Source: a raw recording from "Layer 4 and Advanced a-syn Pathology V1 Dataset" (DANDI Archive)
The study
Alpha-synuclein preformed fibrils, which seed Lewy-like aggregates, were injected into mouse primary visual cortex (V1), and neuronal calcium was imaged there in vivo: in layer 4 at 3-6 months after injection, and in other mice at an advanced stage.

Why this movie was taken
It is one of many runs, spontaneous or with visual stimulation, collected to follow V1 activity. This is a stimulation run (DG, read as drifting gratings) in a live Scnn1a-Cre:GCaMP8s mouse at 6 months; stimulus times are not stored, and fibril or control injection is not stated. Two-photon imaging of GCaMP8s, mainly in layer 4 excitatory neurons; it brightens when they fire and does not label aggregates. Left: fluorescence, fixed contrast. Right: same field, dF/F against each pixel's 30th percentile in the clip, 0% (black) to +108% (white); fine speckle is noise and embossed edges are tissue motion. Acquired at 10 Hz, 4 raw frames averaged per frame (0.4 s); 150 frames, 0-59.6 s, from raw frames 718-1317 of 1500. Rigidly aligned, smoothed; bleaching not corrected. Scale and orientation unknown. Not chosen for content; may be uneventful.

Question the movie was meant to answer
Which cells, if any, change in GCaMP8s fluorescence during the run, when, and are changes shared or independent?

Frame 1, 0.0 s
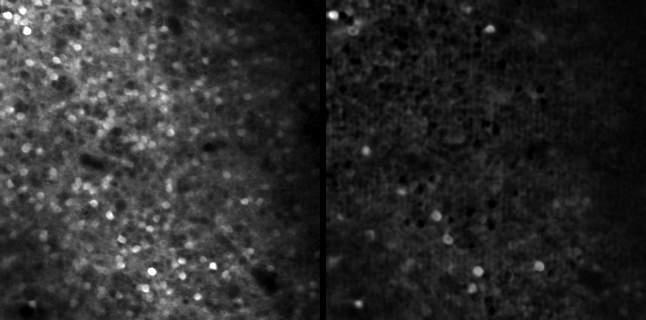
A small, scattered set of layer 4 neurons in mouse V1 is active while most of its neighbours stay near baseline. These are mainly excitatory cells that, from other work, receive thalamic visual input, excite one another locally and pass signals to layer 2/3, while inhibition keeps firing sparse. When a cell spikes, calcium enters through voltage-gated channels and binds GCaMP8s; as calcium is pumped out, the fluorescence decays. Drifting gratings should recruit cells by orientation and direction preference, which in mouse are intermixed, so neighbours need not respond together. The experiment asks whether seeded alpha-synuclein alters this activity, but the sensor shows no aggregates and this animal's injection is unstated.

Packed round somata lie in a labelled neuropil crossed by unlabelled gaps, probably blood vessels in the case of the larger elongated ones. Roughly ten somata stand clearly above their own baseline in dF/F, spaced apart among quiet cells. Several cells with bright raw fluorescence show little dF/F, so resting brightness, which also reflects expression and focus, is a poor guide to firing. The neuropil is raised by about 9% across the field, so some activity may already be shared by many dendrites and axons. One frame cannot tell whether these cells were driven by a grating or fired spontaneously, or whether they rose together.

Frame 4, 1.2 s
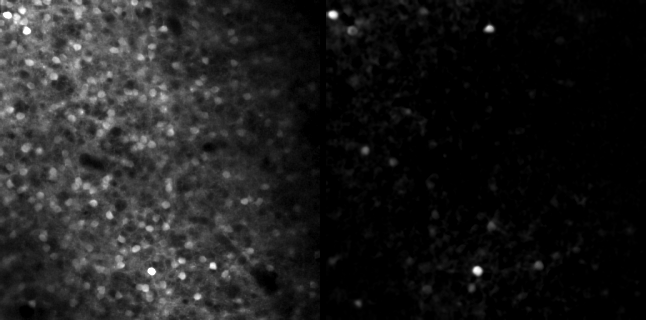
The population is coming down from a weak shared activation while a few neurons keep firing or fire anew. The neuropil falls from about 9% to baseline across the field by 1.2 s, mostly after 0.4 s. In mouse V1 it reflects many axons, dendrites and synapses (PMC5519560), so its fall suggests that common synaptic drive is subsiding, perhaps between gratings or after a spontaneous up-state. Quiet somata that stood out as dark holes in that haze disappear as it clears, which argues against a uniform brightness change.

Individual cells do not follow one time course. Two mid-field somata fade within about 0.8 s, as expected when spiking stops and calcium is cleared. One lower soma instead rises by 0.4 s and stays near the top of the scale to 1.2 s, implying further spikes. A cell near the upper edge rises with it at 0.4 s, from about 60% to 100%, then declines more steadily, so it probably stopped firing sooner. A small lower cell appears at 0.8 s and begins to weaken.

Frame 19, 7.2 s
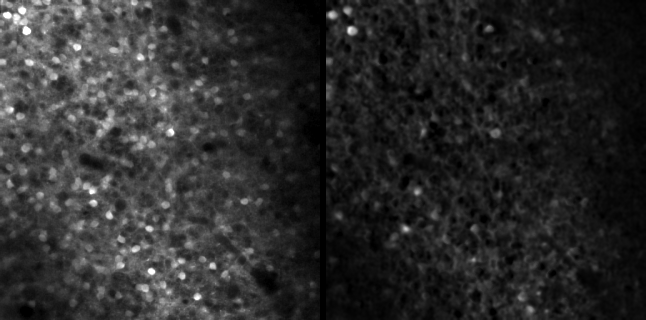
The population first goes quiet, then shared activation returns in two steps. The neuropil is at baseline until 3.2 s, and the lower soma that had kept firing has decayed to about a quarter of its peak by then, as expected once spiking stops and calcium is cleared. A cell in the upper-left cluster rises by 3.2 s and stays high to 7.2 s, which implies repeated spiking independent of the field-wide trend.

Weak, patchy neuropil signals at 3.6-5.2 s lead to a first broad but brief rise at 5.6-6.0 s, strongest in the upper left. Within that one frame two mid-field somata, another upper-left cell and a few others switch on together, so common input probably brought them to threshold. At 6.4-6.8 s the signal persists only in the lower field while the upper field falls to baseline. By 7.2 s neuropil is raised by about 9% across most of the labelled tissue, another mid-field soma has joined, and one of the earlier two is fading. Quiet somata again appear as dark holes, so the shared signal probably comes mainly from dendrites and axons, including those of cells outside this plane. Because different regions lead the two rises, no single direction of spread is evident. A grating onset or a spontaneous up-state would both fit.

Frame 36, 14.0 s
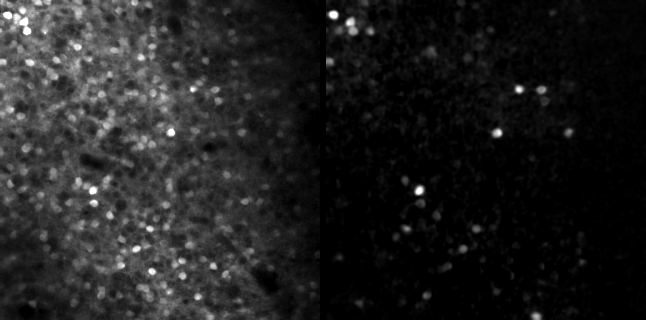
Shared activation waxes and wanes, then culminates in a strong, broad recruitment of layer 4 neurons at 13.2-13.6 s. Neuropil is raised at 7.2-9.6 s, low at 10.0-10.8 s and raised again from 11.2 s; it peaks near 12% at 13.2 s and collapses by 14.0 s. Recurrent or visual drive probably arrives in bouts, but without stimulus times these cannot be matched to gratings.

Somata follow their own courses on top of this. One mid-field cell climbs from 9.2 s and stays bright to 14.0 s, through the neuropil dip, implying sustained or repeated spiking. A lower group brightens in changing combinations at 9.6-12.8 s, then fades, while a cell near the upper edge peaks at 11.6 s. In the upper-left cluster, activity shifts from one cell to its neighbours.

At 12.8-13.2 s several upper-right cells, a neighbour of the bright mid-field cell and a cell at the lower edge all brighten as neuropil reaches its peak. About 17 somata then stand well above their surroundings. This group fits a common input strong enough to bring many separate cells to threshold. By 14.0 s the neuropil is gone, but most of these somata are still bright, as expected because calcium takes longer to clear from a strongly active soma; some may still be firing.

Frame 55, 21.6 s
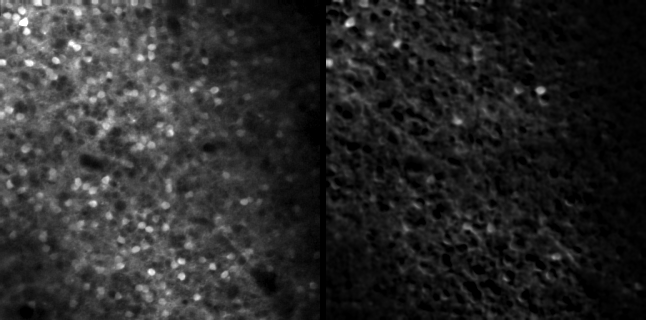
The network falls quiet again, then a shared activation appears to return. Weak, interrupted neuropil rises accompany the declining somata at 14.8-17.2 s, but by 17.6 s the neuropil is at baseline and by 19.2 s nearly all somata are too. Loss of common drive, perhaps between gratings, could explain this, as could the end of a spontaneous bout.

The active neurons do not switch off together. The side-by-side upper-right pair fades mostly by 16.4 s, whereas the mid-field soma dims by 14.8 s and returns to the top of the scale at 15.6-16.0 s. That rebound implies new spikes rather than lingering calcium. A cell in the upper left also brightens at 15.6 s and holds to 16.4 s, then fades, so one weak bout probably drove both. A cell at the lower edge stays moderately bright even through the lull.

Neuropil rises slightly at 20.0-20.4 s, vanishes at 20.8 s, and rises broadly at 21.2-21.6 s around dark, quiet somata. A few cells stand out, including two in the upper left and one in the upper right whose lower neighbour had been brighter at 20.4 s. Fine structure changes at 21.2-21.6 s because the imaged plane shifts in depth, so the neural size of this last rise is uncertain.

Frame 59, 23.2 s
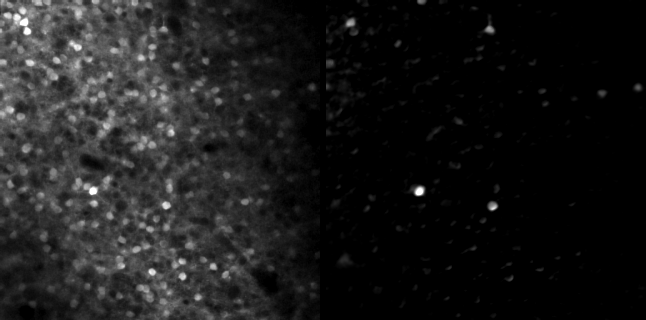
A shared activation ends here, but it leaves a few strongly firing layer 4 neurons. The neuropil stays raised at 22.0-22.4 s and falls to baseline by 23.2 s. The tissue is most displaced in depth at 22.0 s, when fine structure differs most from its resting pattern even though embossing is weak, so part of this rise and fall may come from a changed plane.

Recruitment is staggered, which a single plane shift would not produce. An upper-left cell peaks at 22.0 s and fades. One mid-field cell is bright by 22.0 s, and its right-hand neighbour climbs through 22.4 s to a peak at 22.8 s; both are still bright at 23.2 s, when the plane has largely returned, so they probably fired. Three cells in a row toward the right edge appear at 22.0-22.4 s and fade; they are less certain, because new cells can enter focus during the shift. A cell near the upper edge turns on only at 23.2 s, after the shared signal has gone.

Thin processes, probably dendrites, show beside the first mid-field cell at 22.4 s, consistent with back-propagating spikes. They fade before its soma, perhaps because thin branches clear calcium faster, though the plane shift could hide them. Different tuning or local inputs could explain the staggering.

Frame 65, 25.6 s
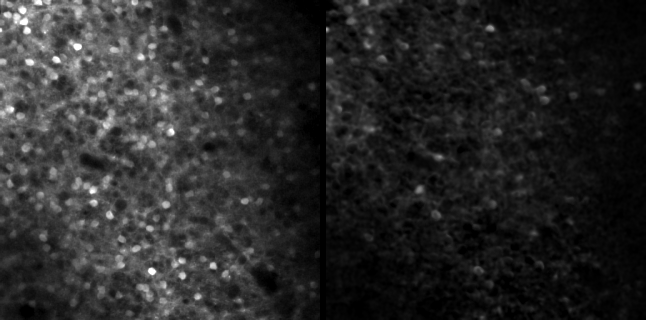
The layer 4 neurons left active after the last shared event wind down at their own rates, and a new population-wide activation begins by 25.6 s. Of the two mid-field cells, the right-hand one is already dimmer at 23.6 s, while its neighbour stays bright longer and fades over about 2 s. That is slow for GCaMP8s after a brief burst, so its firing probably tapered off rather than stopped at once. The cell near the upper edge brightens further by 23.6 s, holds to about 24.4 s, then declines.

Two adjacent upper-right somata and a few lower cells brighten together at 24.0 s, then mostly fade by 24.8 s. The surrounding haze is strongly embossed then, so motion leaves a neuropil contribution uncertain.

At 25.6 s neuropil rises within one frame, most in the upper left, with quiet somata again dark and less embossing. A short elongated process near the vessel-like gap, possibly a dendrite, brightens too. Renewed common input, visual or spontaneous, would fit, although a focus shift could contribute.

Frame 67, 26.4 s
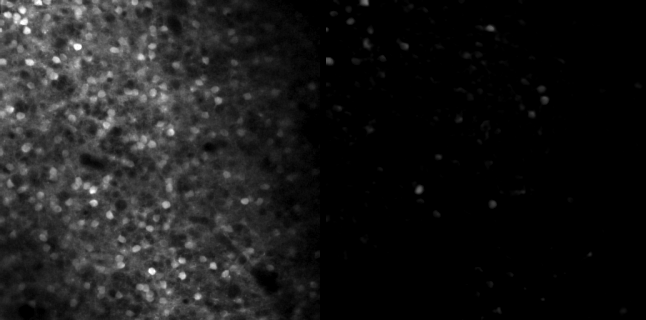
The shared activation seen at 25.6 s collapses almost as soon as it appears, leaving scattered layer 4 neurons with raised calcium. The neuropil has dropped from about 7% to 1% by 26.0 s, lingering longest in the upper left, and is at baseline by 26.4 s. It therefore looks like a brief pulse rather than the start of a sustained bout, as if synaptic drive ended quickly. The tissue's fine structure stays steady throughout, so a focus shift is an unlikely cause.

Somata again outlast the common signal. The two mid-field cells active since about 22 s remain visible; the left one rises slightly at 26.0 s, which suggests a few more spikes, while the right one continues its slow decline. Beside the upper-right pair, a third neuron brightens sharply at 26.0 s and dims by 26.4 s, probably after a short burst, while the pair fades less. Such staggered neighbours suggest partly separate inputs or tuning.

The supposed dendrite beside the vessel-like gap now looks like a small soma with fine processes: its tails fade first, leaving a dim, rounded body.

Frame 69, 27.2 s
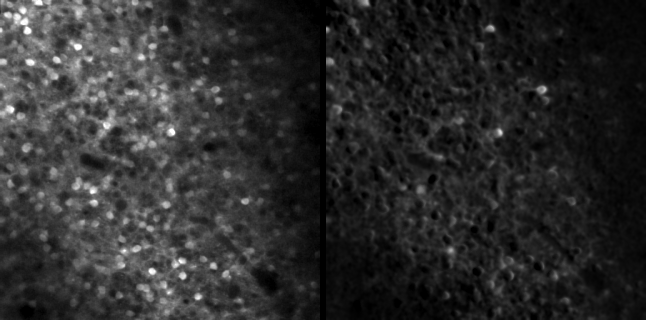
A new shared activation appears about 1.6 s after the last brief pulse, and it recruits a partly different set of layer 4 neurons. Only faint, patchy signals show at 26.8 s, mostly in the lower field. By 27.2 s neuropil is raised by about 9% across most of the labelled tissue around dark, quiet somata. Another bout of visual or recurrent drive would fit. Embossing shows a small sideways movement, which can sharpen edges but would not by itself brighten the whole field, so much of this rise is probably neural.

The cells take part selectively. A soma right of mid-field is faint at 26.8 s and bright at 27.2 s, implying new spikes, as do the upper member of the upper-right pair and the cell near the upper edge, which brightens again. A lower soma joins them. Of the two mid-field cells that had outlasted the previous pulse, the left one, below the vessel-like gap, rises modestly with the haze and the right one scarcely stands out from it, so neither shows a strong new burst. The thin structure beside the gap brightens too, as in the previous pulse.

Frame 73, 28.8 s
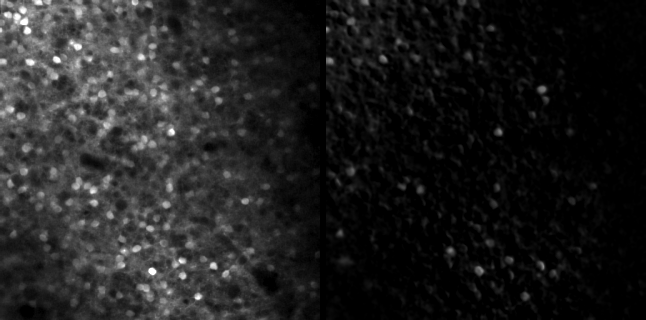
The shared activation lasts about a second, then subsides while a different set of layer 4 neurons takes over. Neuropil stays near 10% at 27.6-28.0 s, halves by 28.4 s and reaches baseline across most of the tissue by 28.8 s, as if common drive had ended. The tissue's fine structure hardly changes, so this fall is probably neural.

Recruitment is again staggered. In the upper-right pair, the upper member is strongest at 27.6-28.0 s and the lower peaks at 28.0 s. Below the vessel-like gap, the mid-field neuron is still active from before, and its left neighbour joins at 27.6 s; an upper-left cell peaks at 28.0 s. All then fade gradually, as calcium clears. Several lower-field somata stand out only from 28.4 s, as neuropil falls, so they probably fired late, on separate inputs or tuning rather than simply following the common signal.

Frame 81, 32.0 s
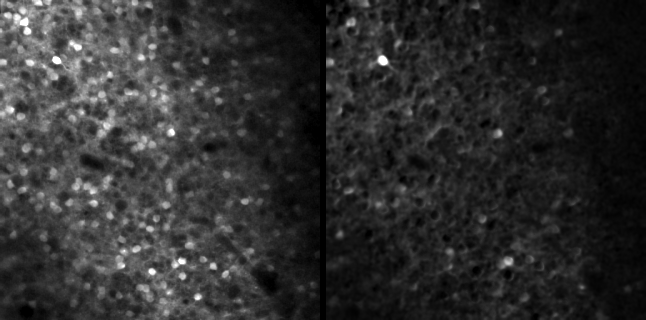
The network passes through its deepest lull so far, then a new shared activation builds over about a second. The late-firing lower somata are still visible at 29.2 s and nearly at baseline by 30.4 s, as expected when spiking stops and calcium is cleared. No soma stands out at 30.4 s, and the tissue is well in focus then, so the lull is probably a real pause in firing across the field.

Weak, patchy signals return first in the lower field at 30.8 s, as just before the 7.2 s rise, and the lower member of the upper-right pair brightens. Neuropil then rises in the lower and right field at 31.2 s and reaches the upper left last. It is raised broadly by 31.6 s with little embossing, which supports real synaptic drive, and peaks near 11% at 32.0 s.

Recruitment changes within this rise. Three upper mid-field somata bright at 31.6 s dim by 32.0 s, while an upper-left neuron jumps from modest to the brightest in the field within 0.4 s, probably a strong burst. A thin process beside it, probably a dendrite, also shows. Two adjacent lower cells brighten too, so the common drive apparently reaches cells at different times.

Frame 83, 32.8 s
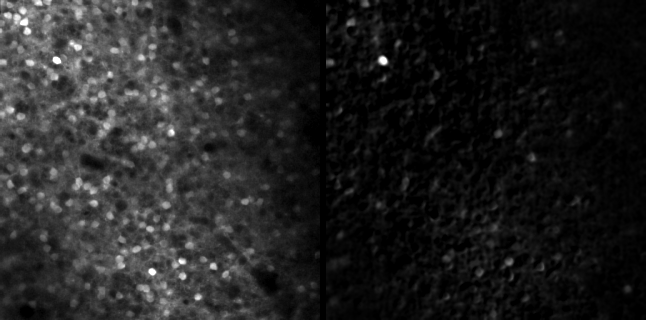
The shared activation collapses within about 0.8 s, but the strongly firing upper-left neuron outlasts it. Neuropil is already lower by 32.4 s and near baseline by 32.8 s, especially in the upper field, while faint signal lingers lower down. Withdrawal of common synaptic drive would explain this. Embossing at 32.8 s shows a small sideways movement, which blurs edges but would not by itself darken the whole field.

The upper-left soma stays at the top of the dF/F scale throughout, so continued spiking cannot be separated from slow clearance of a large calcium load. Its thin process fades by 32.8 s, again ahead of the soma, as expected if fine dendrites clear calcium faster, although defocus could also hide it.

The mid-field soma and the two adjacent lower cells dim over the same period, probably as their firing stops. Against this trend, one soma right of mid-field and another near the lower right edge stand out only at 32.8 s, suggesting late, separate recruitment, though weakly.

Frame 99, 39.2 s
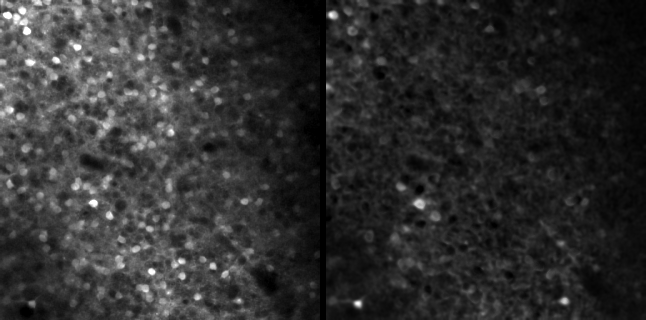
The layer 4 population sinks into a lull, shows one brief shared activation at 35.2-36.0 s, and then builds a larger one from 37.6 s. Neuropil is at baseline by 33.6-34.8 s while the tissue stays well in focus, so common drive has probably stopped. The strongly firing upper-left neuron falls to half by about 34.0 s and then declines slowly to near baseline by 38.0 s, too slowly for one brief burst, so its spiking probably tapered off.

The 35.2 s rise appears within one frame at about 6%; it accompanies two adjacent right-hand cells and several lower ones and is gone by 36.4 s. At 37.6 s neuropil rises strongly in the lower and left field and less in the upper right. It sags by 38.8 s, and a second surge at 39.2 s covers the whole field. Drive that arrives in pulses and reaches regions unequally would fit.

A lower-left corner neuron lights up at 37.6 s and shows thin processes, probably dendrites. By 39.2 s a mid-left cluster fires strongly beside somata that stay dark, implying selective recruitment, and the lower-right cell active at 36.0 s brightens again, implying new spikes.

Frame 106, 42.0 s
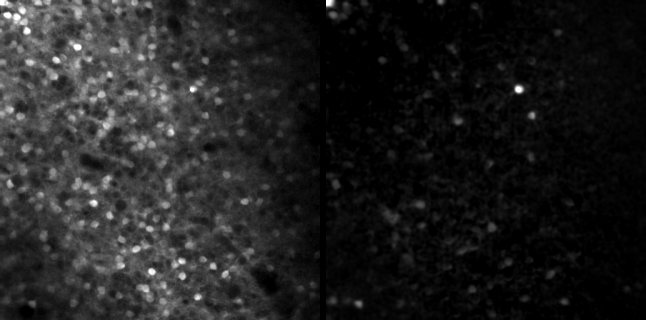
The shared activation peaks, ebbs, returns at full strength and then collapses, while firing passes from one group of layer 4 neurons to others. Neuropil is near 13% at 39.6 s, about half that by 40.8 s, especially toward the right, and back to 11-14% at 41.2-41.6 s. It falls almost to baseline by 42.0 s. Two surges of common drive about 2 s apart would fit; embossing at 41.6 s shows slight sideways movement, too small to produce so broad a change.

The mid-left cluster, joined by a cell just below it at 39.6 s, dims markedly by 40.8 s, as expected when spiking stops and calcium clears. Several upper-left somata brighten in that same dip, so they are not simply following the common signal.

One upper-right neuron rises at 41.2 s, reaches the top of the dF/F scale by 41.6 s and stays there as the neuropil collapses. It brightens in raw fluorescence too, so a strong burst is likely. A neighbour peaks with it but fades sooner, suggesting that it fired less or stopped earlier.

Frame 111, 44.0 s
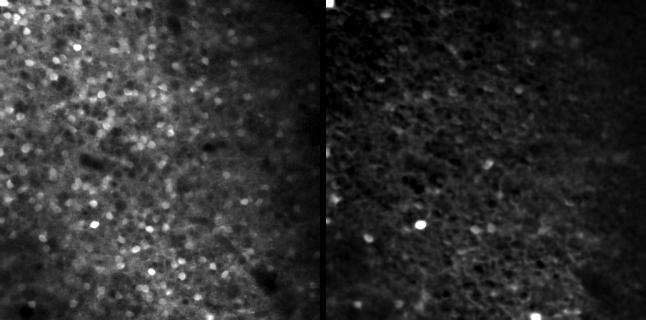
Two layer 4 neurons begin firing strongly during the lull, one after the other, and a shared activation follows about a second after the first. Neuropil is lowest at 42.4 s, shows faint signal in the lower field by 42.8-43.2 s, and is raised across most of the tissue by 43.6-44.0 s around dark, quiet somata, more in the lower and right field than in the upper left. Renewed visual or recurrent drive would fit.

The first neuron, left of mid-field and low, climbs from 42.4 s, reaches the top of the dF/F scale by 43.2 s and stays there. Sensors of this family rise in far less time than this after a spike (PMC10060165), so spikes probably accumulated over several hundred milliseconds. A thin process beside it at 43.2 s is probably a dendrite. A cell at the lower edge starts at 42.8 s and is at the top of the scale by 43.6 s, also ahead of the neuropil.

Meanwhile the upper-right neuron decays from its burst, to about half by 42.8-43.2 s and a third by 44.0 s, as expected while calcium clears. Other cells join only at 43.6 s, so recruitment is again staggered.

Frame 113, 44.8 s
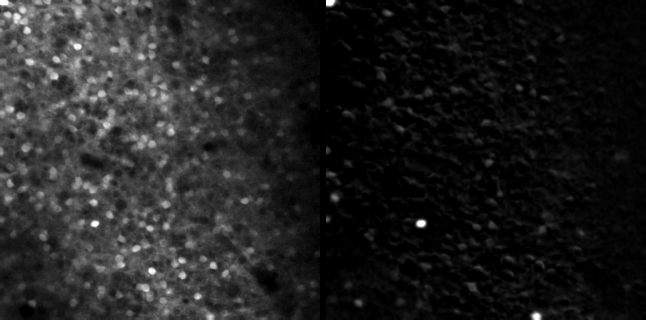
The shared activation ends about a second after it filled the field, while the layer 4 neuron that fired before it still holds a large calcium load. Neuropil has already dropped substantially by 44.4 s, before strong embossing appears, so withdrawal of common synaptic drive is the likelier cause. By 44.8 s it is at baseline, but embossing across the field means that tissue motion probably exaggerates this last step.

The early neuron remains at the top of the dF/F scale, where a modest decline would be hidden, so slow clearance and continued spiking both fit. Its bright spot is slightly smaller at 44.8 s, perhaps the start of decay. The lower-edge cell also outlasts the neuropil.

Weaker participants decay at different rates: two adjacent lower cells and one toward the lower left dim by 44.4 s, whereas a mid-field soma fades mainly afterward. No new strongly active cell stands out, unlike after several earlier events.

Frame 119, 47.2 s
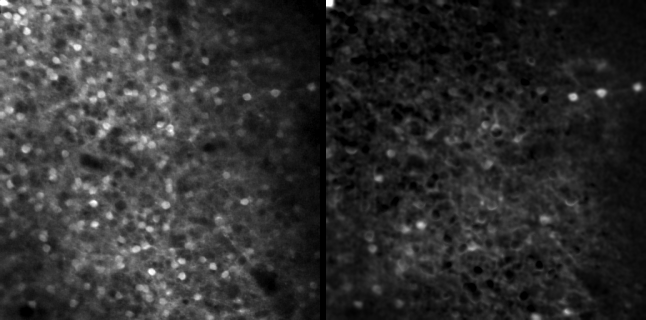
A shared activation returns after a lull of about a second, and three upper-right neurons join it abruptly. Neuropil is near baseline to 45.6 s, apart from faint lower-field signal, rises broadly by 46.4 s, dips slightly at 46.8 s and reaches about 11% by 47.2 s. The tissue shifts in depth from 46.0 s, as its changed fine structure shows, so the changed plane may account for part of this rise.

The three neurons, spaced along a row, are faint at 46.8 s and bright together by 47.2 s, also in raw fluorescence. The same three appeared together during the earlier depth shift at 22.0-22.4 s, so the plane reached during such shifts probably shows them better. The plane was already displaced at 46.4 s without their lighting up fully, however, so near-simultaneous bursts from shared input remain likely. A thin process, dendrite or axon, runs between them, but a synaptic connection cannot be inferred.

Several upper mid-field cells flare for a single frame at 46.4 s, when the image moves most, so they are uncertain. A mid-left cell stays bright to 46.8 s. The early neuron has been shrinking from the top of the scale since 44.4 s and is clearly dimmer by 47.2 s, as expected while calcium clears. The lower-edge cell fades too.

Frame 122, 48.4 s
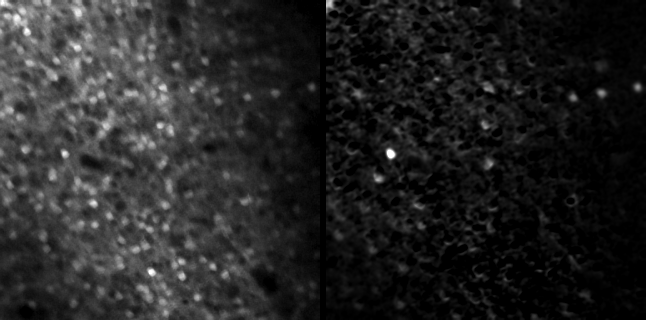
The shared activation peaks at 47.6 s and ends within about 0.8 s, while a neuron beside the vessel-like gap takes over as the most active cell. Neuropil reaches about 14% at 47.6 s, its highest so far, and drops to 8% by 48.0 s and 4% by 48.4 s. Somata are blurred in raw fluorescence throughout, because the tissue is displaced in depth, so neuropil amplitude is uncertain here.

The neuron beside the gap, moderately bright at 47.2 s, brightens sharply by 47.6 s and stays at the top of the dF/F scale through 48.4 s, as expected after a strong burst, with or without continued spiking. A mid-field neuron rises with it but has halved by 48.4 s, implying fewer spikes or an earlier stop. Both jump as the shared signal peaks, so common drive probably recruited them.

The upper-right trio, which rose together, peaks at 47.6 s, is still bright at 48.0 s and then dims, the member nearest mid-field most. The plane stays displaced while they fade, so calcium clearance is the likelier cause. The neuron that began firing at 42.4 s approaches baseline.

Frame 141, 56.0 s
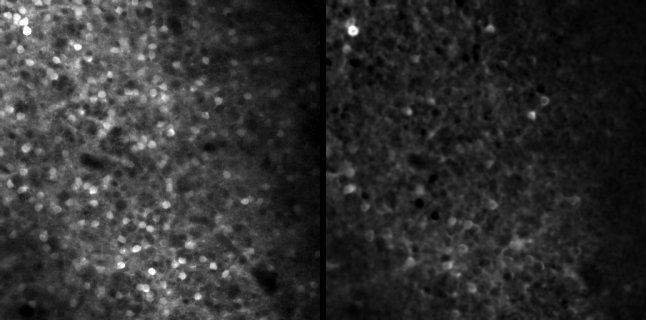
A shared activation lasting about 1.5 s, at 48.8-50.0 s, is followed by a long lull in layer 4, and broad activity returns by 56.0 s. In the first event neuropil is raised most in the upper field, but the tissue is still displaced in depth, so its neural size is uncertain. It reaches baseline by 50.8 s, as somata come back into focus.

Firing changes hands within it. Several upper-field cells brighten at 49.2 s; at 50.0 s one upper-left neuron and the mid-field neuron below the gap, active earlier in the clip, jump from near baseline to the top of the scale, while neuropil is already falling. The neuron beside the gap stays at the top to about 50.4 s, then fades over about 3 s, as expected while calcium clears and firing tapers. These cells have fallen to about half or less by 52.0 s, and no soma stands out at 54.0-54.8 s.

Neuropil rises weakly at 54.8 s and reaches about 12% at 56.0 s, supporting renewed visual or spontaneous drive. One upper-left neuron jumps to the top of the scale, probably bursting; its centre rises less than its rim although the two are similarly bright at rest, so calcium may be reaching the nucleus more slowly. Modest rises in many lower somata suggest broader, weaker recruitment.

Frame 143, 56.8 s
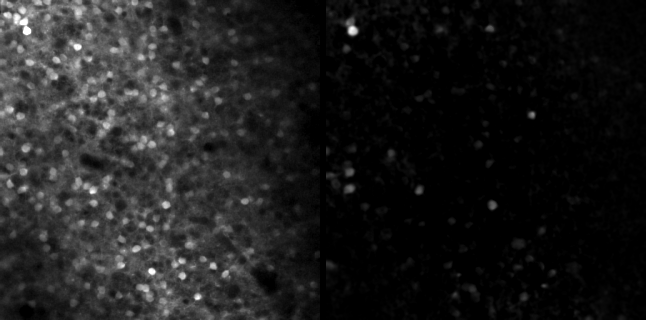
The shared activation subsides within about 0.8 s, leaving several layer 4 neurons with raised calcium. Neuropil is already lower at 56.4 s, especially in the lower field, and at baseline by 56.8 s. Withdrawal of common synaptic drive would fit, and the imaged plane stays steady in depth.

Some cells peak while the common signal is waning. A soma below and right of mid-field, a cell below the vessel-like gap, and one upper-right neuron brighten sharply by 56.4 s, implying new spikes, while many weakly recruited lower cells already fade. Another soma beside the gap appears at 56.4 s. All four dim by 56.8 s but remain visible, as expected if calcium is clearing after short bursts, with less neuropil haze overlying them.

The upper-left neuron stays at the top of the dF/F scale. Its dark centre fills by 56.4 s, so the earlier ring is not a fixed gap in the sensor; calcium rising later in the nucleus than in the surrounding cytoplasm would fit, though the top of the scale hides any remaining difference.

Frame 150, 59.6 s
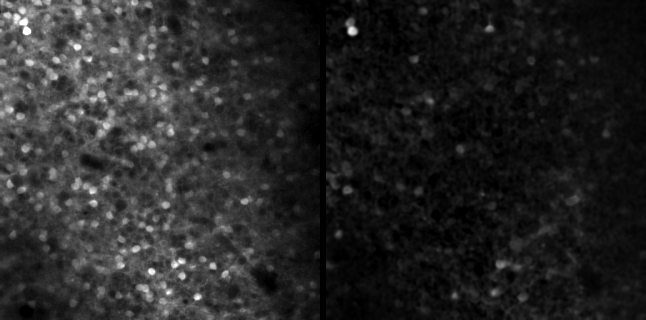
The layer 4 population passes through a lull of about two seconds, and a new shared activation begins as the clip ends. The four cells left active at 56.8 s fade to near baseline by 58.4 s, as expected while calcium clears. Only faint lower-field signal shows at 58.8 s, then neuropil rises across the field within one frame and stays raised to 59.6 s around dark, quiet somata. Renewed visual or spontaneous drive would fit, although an accompanying focus shift could inflate the rise.

The upper-left neuron dims by 57.6-58.4 s and brightens again from 58.8 s, before the neuropil, so it probably fired anew; its upper neighbour joins. Two adjacent lower cells brighten at 59.2 s, the left one further by 59.6 s, when a cell near the upper edge also stands out. A slanting process near the lower pair, possibly a dendrite, brightens too.

Over the clip, recurring shared activation thus overlies independently timed firing, but neither can be assigned to gratings or to alpha-synuclein.

